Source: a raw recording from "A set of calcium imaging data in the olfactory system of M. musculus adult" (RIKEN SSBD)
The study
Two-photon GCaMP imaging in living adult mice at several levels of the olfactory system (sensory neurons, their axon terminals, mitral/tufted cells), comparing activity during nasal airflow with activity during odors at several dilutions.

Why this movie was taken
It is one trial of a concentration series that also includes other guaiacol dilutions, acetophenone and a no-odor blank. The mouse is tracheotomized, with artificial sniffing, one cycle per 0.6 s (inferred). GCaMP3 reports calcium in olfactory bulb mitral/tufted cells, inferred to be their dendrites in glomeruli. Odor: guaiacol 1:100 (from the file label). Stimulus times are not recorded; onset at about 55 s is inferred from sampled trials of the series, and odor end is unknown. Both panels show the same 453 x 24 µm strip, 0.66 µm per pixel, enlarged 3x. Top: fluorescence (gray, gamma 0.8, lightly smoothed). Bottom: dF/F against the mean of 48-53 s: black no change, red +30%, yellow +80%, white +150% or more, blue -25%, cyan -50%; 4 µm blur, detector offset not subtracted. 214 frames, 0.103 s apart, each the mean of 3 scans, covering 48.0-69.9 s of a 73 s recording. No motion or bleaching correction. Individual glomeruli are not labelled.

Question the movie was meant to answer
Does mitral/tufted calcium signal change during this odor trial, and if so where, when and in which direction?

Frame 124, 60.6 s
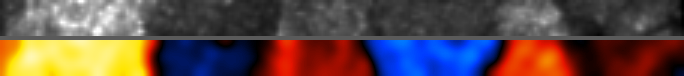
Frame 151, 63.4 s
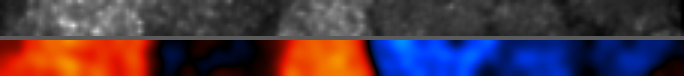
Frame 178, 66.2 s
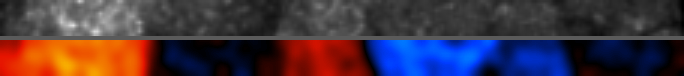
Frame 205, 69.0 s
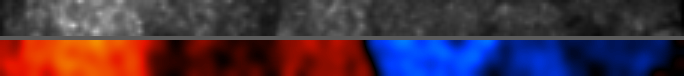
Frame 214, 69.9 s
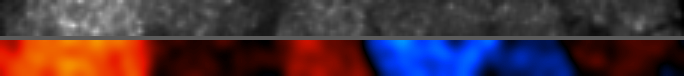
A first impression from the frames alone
Off-rebound followed by a lasting shift in sniff phase. Frames: the tuft is weak at 60.6 s and clearly stronger at 61.7-62.3 s while the outer and small tufts fall, then alternates between strong (63.4 s) and weak (63.6 s). Notes: 20% to 54% at 61.6 s, and crests about 0.25 s later in the sniff than before odor through to the end, while the opposite end keeps its phase. It ends in step with the former weaker responder. The phase delay was already noted during odor, so the rebound cannot have caused it. Inference: odor may change which part of the airflow cycle drives the tuft, through altered inhibition timing or a switch from early tufted-cell to later mitral-cell activity; the latter association with sniff phase is established knowledge.

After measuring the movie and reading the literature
Smell leaves lasting delay in sniff-locked activity
In one small patch of a mouse's smell-processing brain area, activity that rises and falls with each artificial sniff was pushed about a third of a cycle later by a strong odor and stayed late for at least eight seconds after the odor apparently stopped, in single trials at the two strongest dilutions opened; why it stays late was not tested.

What could not be tested comes first: no odor, valve or pump trace exists, cell types are pooled, and each condition is one trial in one mouse. The cause is therefore inference, and odor end (about 61.3 s) is inferred too.

The phenomenon itself is solid. Each bright region, probably a glomerulus, pulses once per 0.60 s artificial sniff at its own moment. The middle tuft is the earliest. During guaiacol 1:100 its pulses move later; near 61.4 s its cycle mean jumps from 40% to about 80% dF/F as the left tuft falls. From then to the end it pulses 206-208 ms later than before odor, against a largest control change of 17 ms in 76 pairs. All parts of the tuft agree, and so do alternate frames, so averaging or an intruding neighbor is unlikely. The delay preceded the rebound, as the reader said. It is not exclusive: the thin process beside it moves +216 ms, perhaps by shared signal, and the left tuft +95 ms, whereas the dim left-center and right-end tufts move about -35 ms. A common pump shift therefore cannot explain it.

A delay of about 208 ms lasting to the end appears in 2 of 3 guaiacol trials (1:100, 1:900). At 1:2700 it wears off to about 34 ms. Acetophenone moves this tuft only 50 ms but another by 209 ms; the no-odor trial shows none.

The recovery at 1:2700 hints at how. Pulses shrink from 11% to 2.7% while the timing returns, then regrow to 5.8%; a simulated constant pulse sliding in time shows no dip. Replacement of a late drive by an early one fits, though onset in the stronger trials shows no comparable dip, and this is one recovery. The reading preferred is that strong odor suppresses an early, clean-air drive and leaves a late one.

Lingering odor remains a serious rival. The phases during and after 1:100 nearly match, persistence grows with dose, and the blank has a response in the brightest tuft, so the delivery was not silent. Against it, in one acetophenone case the tuft is early during odor and late afterwards. Sensory adaptation and altered inhibition are open; a tufted-to-mitral switch is untested.

The nearest opened paper, Moss 2026 (PMC13066794), reports post-odor activity in the same dendrites, apparently not sniff phase. The likely source paper, on odor phase, could not be opened; the in-odor shift is presumably ordinary there. What may be new is only the dose-dependent delay that outlasts odor.

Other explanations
These refine or compete with the best guess and can overlap.
1. Lingering odor alone, about 0.35. For: in-odor phase (260-275 ms) nearly equals post-odor phase (283 ms); persistence falls with dilution; the blank has a +54% response in the brightest tuft from about 55.3 s with an undershoot after 62 s, so the delivery line is contaminated or flow changes at switching. Against: abrupt changes at about 61.3 s; the acetophenone right end is -140 to -180 ms during odor but about +200 to +230 ms after, with an amplitude dip between (1 case). A weaker residue could still give another phase, so not excluded.
2. Sensory-neuron adaptation, about 0.25. For: the brightest tuft stays near -43% and almost unmodulated at 1:100 but recovers at 1:2700. Untested.
3. Altered inhibition and release, about 0.25. For: rebound as the left tuft falls (1:100); acetophenone gives suppression (-12 to -15%), then +34 to +52%. Against: at 1:900 and 1:2700 the left tuft also rises at 61.6 s.
4. Tufted-to-mitral switch, about 0.1. Later phase fits, but published odor effects on mitral cells are an advance, and all blocks shift alike. Not testable with pooled dendrites.
5. Pump or clock shift: excluded as main cause; two well-modulated regions move about -35 ms, the opposite way.
6. Motion, focus or neighbor intrusion: <0.05. Sub-micron offsets and uniform shift, but mean texture changed (r 0.83 vs 0.98 blank), so a small z-shift is not excluded.
7. Slow GCaMP3 decay: may delay large transients, but the delay persists at -10% dF/F (1:900, 69 s).

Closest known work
PMC13066794 (opened, passages; Moss 2026) is nearest: mouse mitral/tufted dendrites keep post-odor responses, anticorrelated with the odor response. Same: lasting post-odor activity in the same compartment. Differs: awake; response patterns rather than sniff phase in the passages read; the main-movie tuft is active during and after guaiacol, not inverted.
PMC7378796 (opened, passages; 2020): sniff-locking of sensory terminals and mitral/tufted cells, odor-evoked phase advance in putative mitral cells. Differs: within odor, opposite direction.
PMC8059884 (opened, passages; 2021): glutamate drive to these dendrites varies in inhalation timing; some responses return slowly after offset; suppression mostly mirrored in input. Makes an input-level origin plausible. No lasting phase shift in passages read.
PMC3610170 (opened, passages; 2013): offset responses explained by sniff bursts in awake mice; here sniffing is artificial.
PMC3578271 (abstract only): juxtaglomerular neurons code offset.
Not openable: Iwata 2017; Patterson 2013 (odor afterimage), citations only.
Left as possibly new: a dose-dependent sniff-phase delay outlasting odor.

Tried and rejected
Common pump-phase drift (opposite sign in two regions). Subset of dendrites (209 blocks agree). Wrong period (difference from right end unchanged). Frame averaging or sampling: each frame averages 3 scans (0.103 s, about 6 per cycle), which can blur but not produce a 206 ms shift absent from the blank; half the frames give the same value. The excerpt starts at 48 s and ends at 69.9 s, so recovery at 1:100 is unseen. Light smoothing, 8-bit gamma display and unsubtracted offset affect dF/F size, not phase sign; the dF/F panel was not used. Rebound as cause of the delay (delay came first). Blank as a perfect control (brightest tuft responds). My first draft wrongly said that neighbors on either side move the other way; a check corrects this. Searches on lasting phase shifts found none, but were limited (27 not run).

